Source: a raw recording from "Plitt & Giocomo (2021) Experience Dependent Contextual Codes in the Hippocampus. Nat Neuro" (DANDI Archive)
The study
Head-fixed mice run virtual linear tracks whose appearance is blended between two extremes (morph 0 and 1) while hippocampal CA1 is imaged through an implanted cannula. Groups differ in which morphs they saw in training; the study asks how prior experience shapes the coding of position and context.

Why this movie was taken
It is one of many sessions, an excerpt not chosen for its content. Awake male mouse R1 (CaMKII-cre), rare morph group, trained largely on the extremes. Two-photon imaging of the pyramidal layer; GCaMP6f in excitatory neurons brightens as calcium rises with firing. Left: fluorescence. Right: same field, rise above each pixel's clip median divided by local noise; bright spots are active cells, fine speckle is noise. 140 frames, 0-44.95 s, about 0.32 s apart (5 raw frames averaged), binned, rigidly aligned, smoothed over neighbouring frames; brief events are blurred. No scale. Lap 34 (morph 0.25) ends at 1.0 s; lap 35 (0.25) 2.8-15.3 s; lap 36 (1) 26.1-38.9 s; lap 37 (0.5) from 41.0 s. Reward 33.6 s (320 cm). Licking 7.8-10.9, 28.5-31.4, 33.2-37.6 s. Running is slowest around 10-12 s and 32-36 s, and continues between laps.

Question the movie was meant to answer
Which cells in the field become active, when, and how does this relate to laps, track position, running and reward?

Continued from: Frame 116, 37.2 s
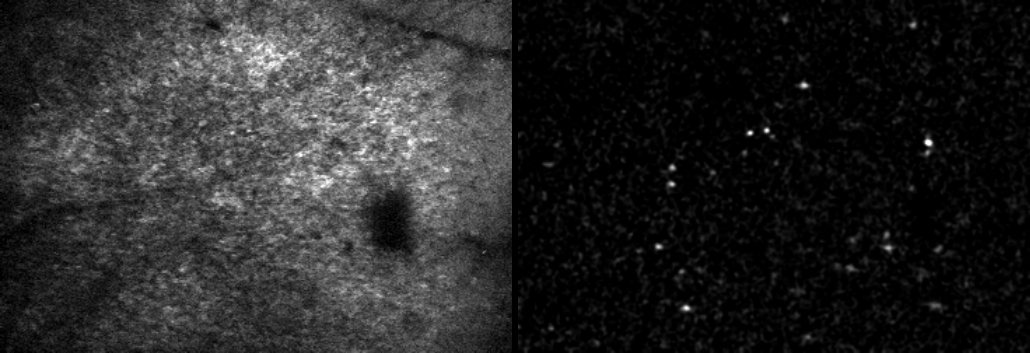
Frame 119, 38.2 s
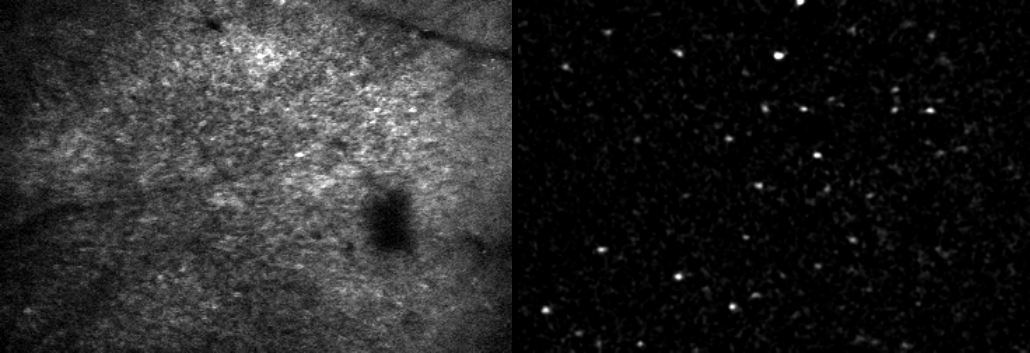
CA1 hands over to a larger, largely new set of cells as licking ends (37.6 s) and the mouse nears the end of lap 36. The cell that brightened again beyond the dark patch peaks near 37.5 s, is still strong at 37.8 s and is almost dark by 38.2 s. A mid-sheet pair fades one cell before the other, so its members again differ in burst timing or size.

Recruitment is abrupt: several scattered cells, faint or undetectable at 37.5 s, are bright by 37.8 s and persist, including one mid-sheet cell clear in raw fluorescence. Lower-sheet cells strengthen later, by 38.2 s, and one appears as its neighbour dims, another staggered pair.

Lap 35 also showed strong recruitment just after licking, so a shared change in network state is possible. But some cells were already faintly active at 37.5 s, and smoothing blurs onsets; late-track place fields or faster running could equally explain it.

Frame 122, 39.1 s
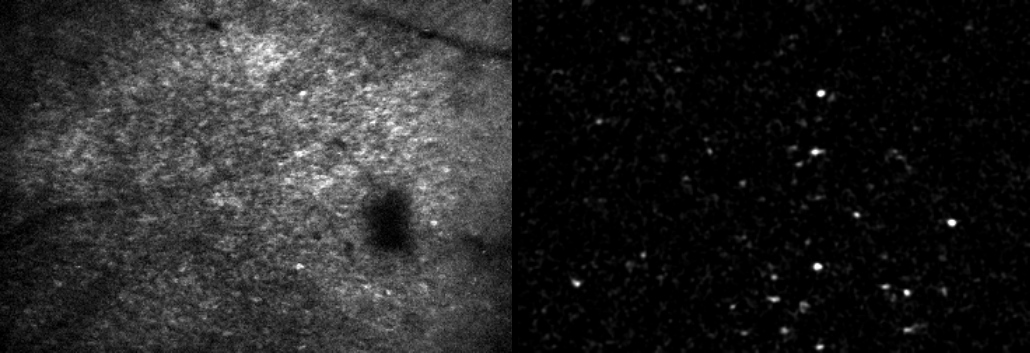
CA1 hands activity to a largely new set of cells across the end of lap 36 (38.9 s), with much of the change under way before the track ends. A cell near the dark patch jumps from faint to very bright between 38.2 and 38.5 s and stays strong, probably after a sudden burst. It lies at the same spot as the one that dominated at 25.5-25.9 s, just before this lap began, so one cell probably fired both late in a gap and late on the track: it is not tied to a single track position, and may follow something else, such as running. An upper-sheet cell peaks by 38.8 s, and one beyond the patch builds to its brightest at 39.1 s; all three are clear in raw fluorescence. Several weaker lower-sheet cells join, while most cells bright at 38.2 s fade.

One lower-sheet cell outlasts these, strong through 38.8 s and nearly dark by 39.1 s. Mid-sheet, one cell dims as a close neighbour takes over.

Since the main recruits were already active on the track, lap end did not trigger them. The sets seen at the ends of laps 34 and 35 (both morph 0.25) do not return here at morph 1, as remapping would predict, though one lap cannot rule out variability.

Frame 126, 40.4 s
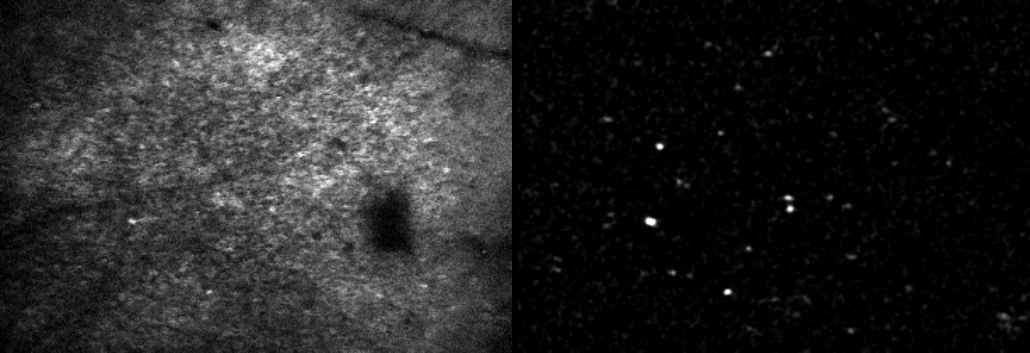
CA1 replaces nearly its whole active set in the short gap after lap 36, and some of the newcomers are cells that fired in the gap after lap 35. The bright upper-sheet cell and the one near the dark patch drop sharply by 39.5 s. A lower-sheet cell lasts through 39.8 s and is nearly dark by 40.1 s, so bursts again differ in timing or size.

Across the sheet from the patch, two neighbours emerge together at 39.5 s and peak at 39.8 s, one outlasting the other. Several cells barely active at 39.8 s are strong by 40.1 s, and the brightest keeps rising to 40.4 s, clear in raw fluorescence.

The mid-sheet pair that joins at 40.1 s lies at the site active at 15.5-17.1 s, and a lower-sheet cell bright at 40.1-40.4 s at one active at 15.8-16.5 s, both about 1-1.5 s after the lap ended. Gap firing therefore recurs in part, as time, distance run or shared gap cues would predict. The match is incomplete: the brightest cell was not strong then, and the vessel-side cell, active after laps 34 and 35, stays silent. Those laps were morph 0.25 and this one morph 1, so the preceding context may shape gap activity, though one gap cannot show it.

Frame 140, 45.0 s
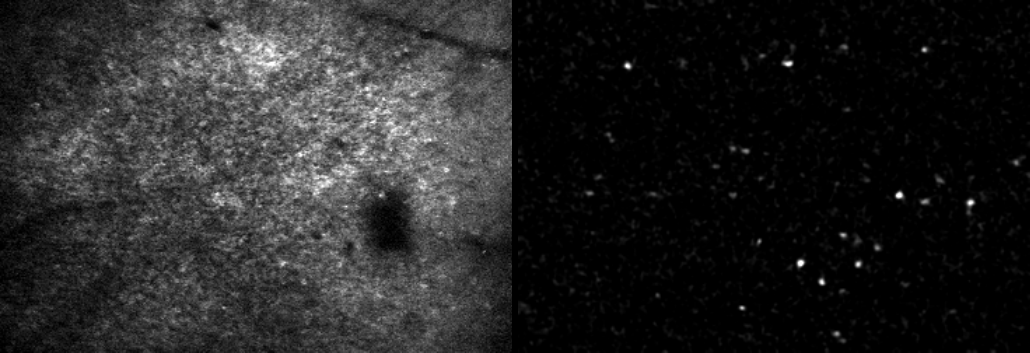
CA1 nearly empties about 1 s into lap 37 (morph 0.5), then recruits new sets while the mouse runs without licking, and a few cells return at track positions where they fired before. A lower-left cell bright at 41.1-42.0 s, in the first part of the track, was also active at 3.2-3.9 s, over the same stretch of lap 35. One cell bright in the gap is still strong at 41.1 s, but by 42.0 s most are faint or dark. Two well-separated cells strong at 42.7 s last through 43.3 s and are nearly dark by 44.3 s.

At 44.3-45.0 s a close pair near the dark patch and one cell beyond it are strong, roughly 230-270 cm along. The pair fired at 29.8-31.0 s and the other cell at 29.4 s, over about the same stretch of lap 36. The row active 3-3.7 s into lap 35 does not return. So this intermediate track brings back cells from both a morph 0.25 lap and a morph 1 lap, each near its earlier position, as place cells would, but too few to say which context the population treats it as.

Overall, sparse, scattered handovers continue on and off the track, and neither licking nor reward explains most of them. Telling position from time, running or remapping needs many tracked laps per morph.

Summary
CA1 pyramidal cells fire sparsely: excitatory input drives a few, and in CA1 generally inhibition keeps most quiet. GCaMP6f reports their bursts as quick rises and slower decays. Throughout the movie, activity passed between small, scattered sets of cells, usually within one to two seconds. At 0.0 s, ending lap 34, a neighbouring pair led; by 1.6 s other cells had replaced it. Sets followed one another early in lap 35 (2.8-6.5 s), thinned from 7.1 s, nearly vanished at 8.4-9.4 s, and recovered by 11.3 s while running was slow. At 14.6-16.8 s the end-of-lap-34 cells fired again in a similar order. Firing continued through the long gap (15.3-26.1 s), sinking to one or two strong cells at 24-25.5 s. In lap 36, recruitment continued through the first licking bout (28.5-31.4 s) and around reward (33.6 s), nearly stopped by 36.2 s after the mouse had stood almost still, then resumed strongly from 37.8 s. Lap 37 showed another lull at 42.0 s and new sets by 45.0 s.

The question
The movie answers this in part. The sets at 0.0, 7.4, 27.5, 34.3 and 45.0 s are largely different, but some cells recur where laps can be matched. About twenty sites active around the end of lap 34 fired again around the end of lap 35 (two expected by chance), both at morph 0.25. A few cells recurred at matched track positions between laps 35 and 37 (3.6 and 41.4 s) and laps 36 and 37 (about 30 and 44.6 s). Laps 35 and 36 (morph 0.25 and 1) shared little at matched positions. This fits place coding with remapping between contexts, but it rests on one or two passes each. Activity also recurred in gaps (2.6 and 16.5 s; 16.8 and 40.4 s), so distance run, time or gap cues contribute. In another session of this mouse, cells also recurred at the end of two gaps that followed different morphs. Licking does not dictate firing: the lull at 7.1-7.4 s precedes licking, and recruitment continued during licking at 28.8-29.8 s. Several cells rose before reward (33.3 s), so delivery cannot explain them, though later ones might be reward-related. Speed alone does not set how many cells fire: few were active at 25 s during fast running.

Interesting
First, two neighbouring branched cells at the sheet's corner fired in turn, one at 30.7-33.6 s and another at 33.0-35.9 s. In each, the processes faded before the centre, the centre rose and fell about as fast as ordinary cells, and nearby tissue stayed in focus. They are probably neurons with calcium-filled dendrites, with moderate confidence; volumetric imaging with an astrocyte marker would test this.

Second, the end-of-lap sequence ran on into the gap in similar order after laps 34 and 35, but the vessel-side cell was silent after lap 36 (morph 1). Gap firing may carry the preceding context, or simply vary. The recurrence is well supported, the context effect is not; many gaps sorted by preceding morph, comparing time with distance, would decide.

Third, the population nearly emptied at 8.4-9.4, 24-25.5, 36.2 and 42.0 s. The lull at 36.2 s followed a near stop, but the others came while the mouse was running. Stretches with few recorded fields could explain some, although the stretch that was quiet in lap 35 (about 245-275 cm) held many active cells in lap 36; remapping or network state, perhaps changing inhibition, are alternatives. Imaging interneurons, with local field potential recording, across repeated laps would help. Neighbours also often fired in staggered order (6.1, 28.1-28.8, 33.3-34.3 s); clustering could be chance.

